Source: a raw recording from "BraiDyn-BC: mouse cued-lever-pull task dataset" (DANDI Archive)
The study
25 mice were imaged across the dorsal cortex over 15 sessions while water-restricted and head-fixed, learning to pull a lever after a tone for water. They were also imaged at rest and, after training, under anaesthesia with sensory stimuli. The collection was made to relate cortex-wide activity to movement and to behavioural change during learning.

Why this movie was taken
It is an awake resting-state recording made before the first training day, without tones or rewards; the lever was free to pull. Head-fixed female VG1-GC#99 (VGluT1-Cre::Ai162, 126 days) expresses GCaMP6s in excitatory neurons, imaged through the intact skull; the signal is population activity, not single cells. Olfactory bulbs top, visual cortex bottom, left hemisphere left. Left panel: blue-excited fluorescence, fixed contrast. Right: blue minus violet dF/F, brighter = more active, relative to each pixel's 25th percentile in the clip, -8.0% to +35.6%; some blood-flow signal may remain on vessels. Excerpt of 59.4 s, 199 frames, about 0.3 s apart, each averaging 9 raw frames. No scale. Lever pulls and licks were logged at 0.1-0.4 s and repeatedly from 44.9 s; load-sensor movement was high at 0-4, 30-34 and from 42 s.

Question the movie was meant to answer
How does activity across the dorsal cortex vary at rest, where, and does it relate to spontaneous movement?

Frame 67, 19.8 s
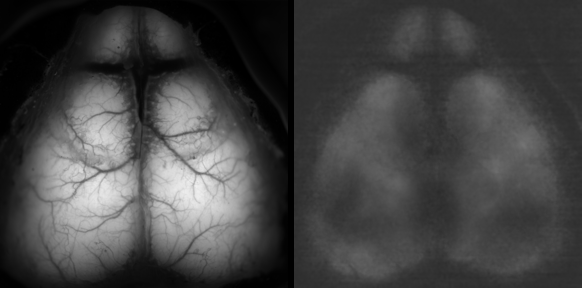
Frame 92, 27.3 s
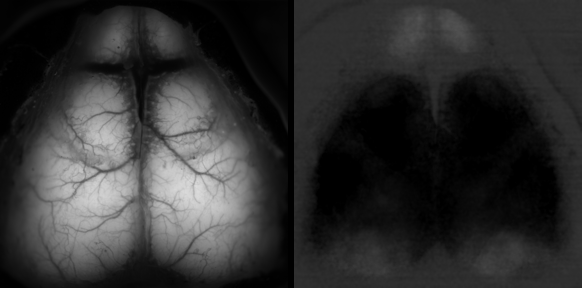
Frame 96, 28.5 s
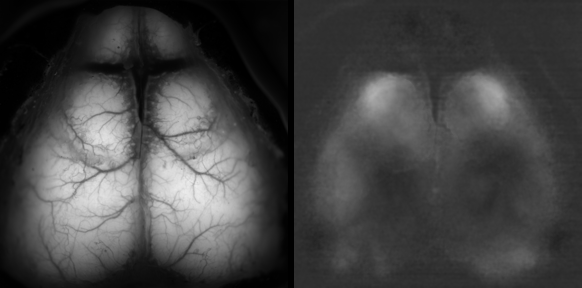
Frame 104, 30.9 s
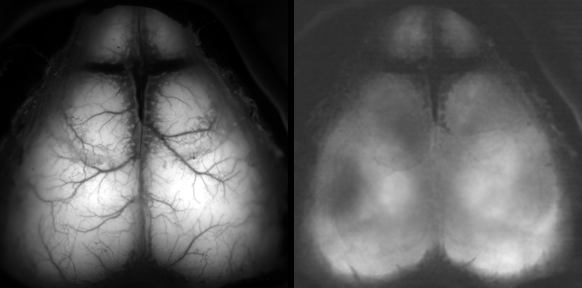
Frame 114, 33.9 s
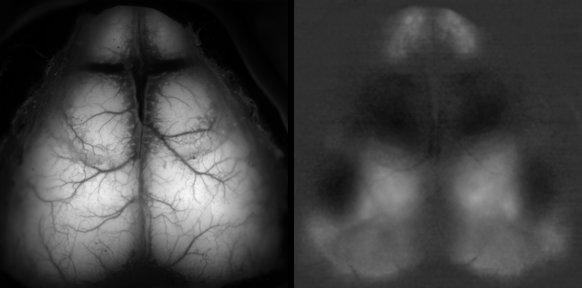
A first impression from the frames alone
A repeating ordered cycle in stillness: brief posterior/broad activation with raised bulbs, then a cortex-wide low, then a frontal motor pulse. Seen: broad or posterior events with raised bulbs at 19.8, 23.1, 26.1 and 35.7-36.0 s are each followed within about 0.3-2 s by lows (20.1, 23.7, 27.3, 37.8 s). After the two deepest lows, anterolateral motor cortex turns on in both hemispheres within 0.3 s. The 3.9 s movement peak, the low after it and the 6.3 s frontal flash fit the same order. Known: arousal fluctuations and up/down alternation occur in quiet wakefulness. Inference: a brief arousal, sniff or sigh event may reset cortex into a synchronized pause, with frontal motor areas first to re-enter the active state. The notes treat the rebound and the bulb link separately; the full three-step order is new here. Frontal pulses are common at rest, so the order could be chance.

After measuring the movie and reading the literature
Bulb peak, then cortical dip; no cycle
In still awake mice, peaks of olfactory-bulb activity were followed within a second by a dip across the cortex in 12 of 23 events (22% expected by chance), but the proposed final burst in frontal motor cortex followed no more often than chance, so the three-step cycle is not supported.

The tests that would establish the proposed mechanism, pupil, face or breathing records, cannot be run on this clip, and the test of the full three-step cycle came out against it.

The first reader proposed a cycle in stillness: posterior or broad activity with raised bulbs, a cortex-wide low, then a frontal motor pulse. The frames are real. Four bulb bumps of 4-8% are followed by lows, the deepest -6.1% at 27.3 s, and anterolateral motor cortex jumps within 0.3 s of the two deepest. But frontal pulses come before three of the four bulb events, and the triplet is at chance here (p=0.45). Over five awake movies a frontal pulse follows 9 of 23 bulb peaks, against 52% for shifted times. Triplets did exceed chance in two other movies, without a rise in mean frontal activity. Frontal cortex led exits from lows only in this movie's corrected signal (three lows), not blue-only, nor in three other testable movies.

One link survives, narrowly. Cortex dips 0.3-0.9 s after 12 of 23 bulb peaks in stillness, against 22% expected; blue-only 15 of 24. This comes from three mice. One resting mouse shows it 6 of 6, another 3 of 5; this movie alone 1 of 4 with drift removed and 4 of 4 without. It is absent under anaesthesia (2 of 8). It persists after deconvolution (23 of 51) but is not significant from bulb onset (11 of 41, p=0.19). Cortical peaks with a bulb rise have only modestly deeper dips (p=0.15 or 0.046). A slow bulb signal trailing cortical bursts is therefore a serious rival.

Could processing produce it? Averaging to 0.3 s, clipping and short excerpts limit the order that can be read. Non-brain corners dim with cortex, but bulbs and the dark gap do not, and areas differ in the same frame, so scattered cortical light is likelier than a lamp dip (inference).

The likeliest cause, inferred only, is small arousal or sniff events. Arousal is known to depolarise then hyperpolarise V1 and auditory cortex (PMC5883328, a check, the nearest paper), and anterolateral frontal fluctuations are known to be strong and random in phase at low arousal (PMC10592480). The source states that bulb and visual traces match pupil in the task. What is left as new is a possible sub-second bulb-linked dip in stillness, needing the full recordings with pupil video.

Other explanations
1. Burst decay plus slow bulb kinetics, with chance order for the frontal step, about 35%. A cortical burst ends, the bulb lags and peaks, and the ordinary fall looks like a low. For: bulb lags cortex in main, other3, other4; dip seen from bulb peaks but not onsets; cortical peaks with a bulb rise have only modestly deeper dips (difference -0.19, p=0.15; -0.34, p=0.046 without drift removal). Against: coefficient after cortical history is negative in 4/5 awake movies without drift removal (3/5 for global cortex with it); dip persists after deconvolution (23/51); other2 has no preceding cortical peak.
2. Breathing/sigh timing of cortical pauses (PMC8786964), about 8%. For: bulb marker, quiescence. Limit: ~4 Hz breathing is averaged out at 0.3 s; no breathing record.
3. Awake hippocampal ripples (PMC9876570), about 3%. For: rise then deactivation. Against: strongest in retrosplenial cortex at about 100 ms; no bulb marker.
4. Light, blood-flow, motion or clipping artefact, about 4%. For: non-brain corners dip with cortex. Against: blue-only agrees, bulbs and dark gap do not dip, areas differ in the same frame, no shift.

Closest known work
Nearest: PMC5883328 (opened by passages): arousal (running, pupil) gives depolarisation then hyperpolarisation in V1/auditory cortex, hyperpolarisation only in barrel cortex. Same: posterior rise then suppression. Differs: running bouts, seconds, voltage, no bulb marker. Left as new: only the sub-second link to bulb peaks in stillness.
PMC10592480 (opened by passages): anterolateral frontal fluctuations large at sustained rest, bilateral, random phase, reduced in locomotion. Same: frontal pulses in stillness. Differs: no bulb-triggered dip.
PMC8786964 (opened by passages): breathing times prefrontal DOWN/UP onsets in quiescence and sleep. Differs: electrophysiology, prefrontal, cycle by cycle.
PMC9876570 (opened by passages): cortical deactivation around awake ripples. Differs: ripple trigger, voltage.
PMC12307678 (source, opened by passages): bulb, V1, retrosplenial track pupil in task. Differs: no rest sequence.

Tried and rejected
- Three-step cycle against shifted events: chance in main; excess in other2 and other4, without mean ALM rise.
- ALM leading exits: main corrected only, 3 lows.
- Late ALM rebound coefficient (1.5-2.4 s): positive once, other4 without drift removal (+0.12, p=0.036), otherwise about zero or negative.
- Dip from bulb onset: not significant.
- My earlier claim that skull edge did not follow the low was wrong.
- Processing limits: 9-frame averaging (0.3 s) blurs order and hides breathing; high-pass can create undershoot, so repeated without it; the right panel subtracts violet and clips at -8%, so blue-only repeated; baseline is each clip's own; 59 s excerpts give 2-6 bulb peaks per awake movie.
- Shifts within still periods are not independent; comparisons uncorrected; regions hand-placed.
- Needed and not possible here: pupil, face and breathing records, full 10-min recordings, more mice.

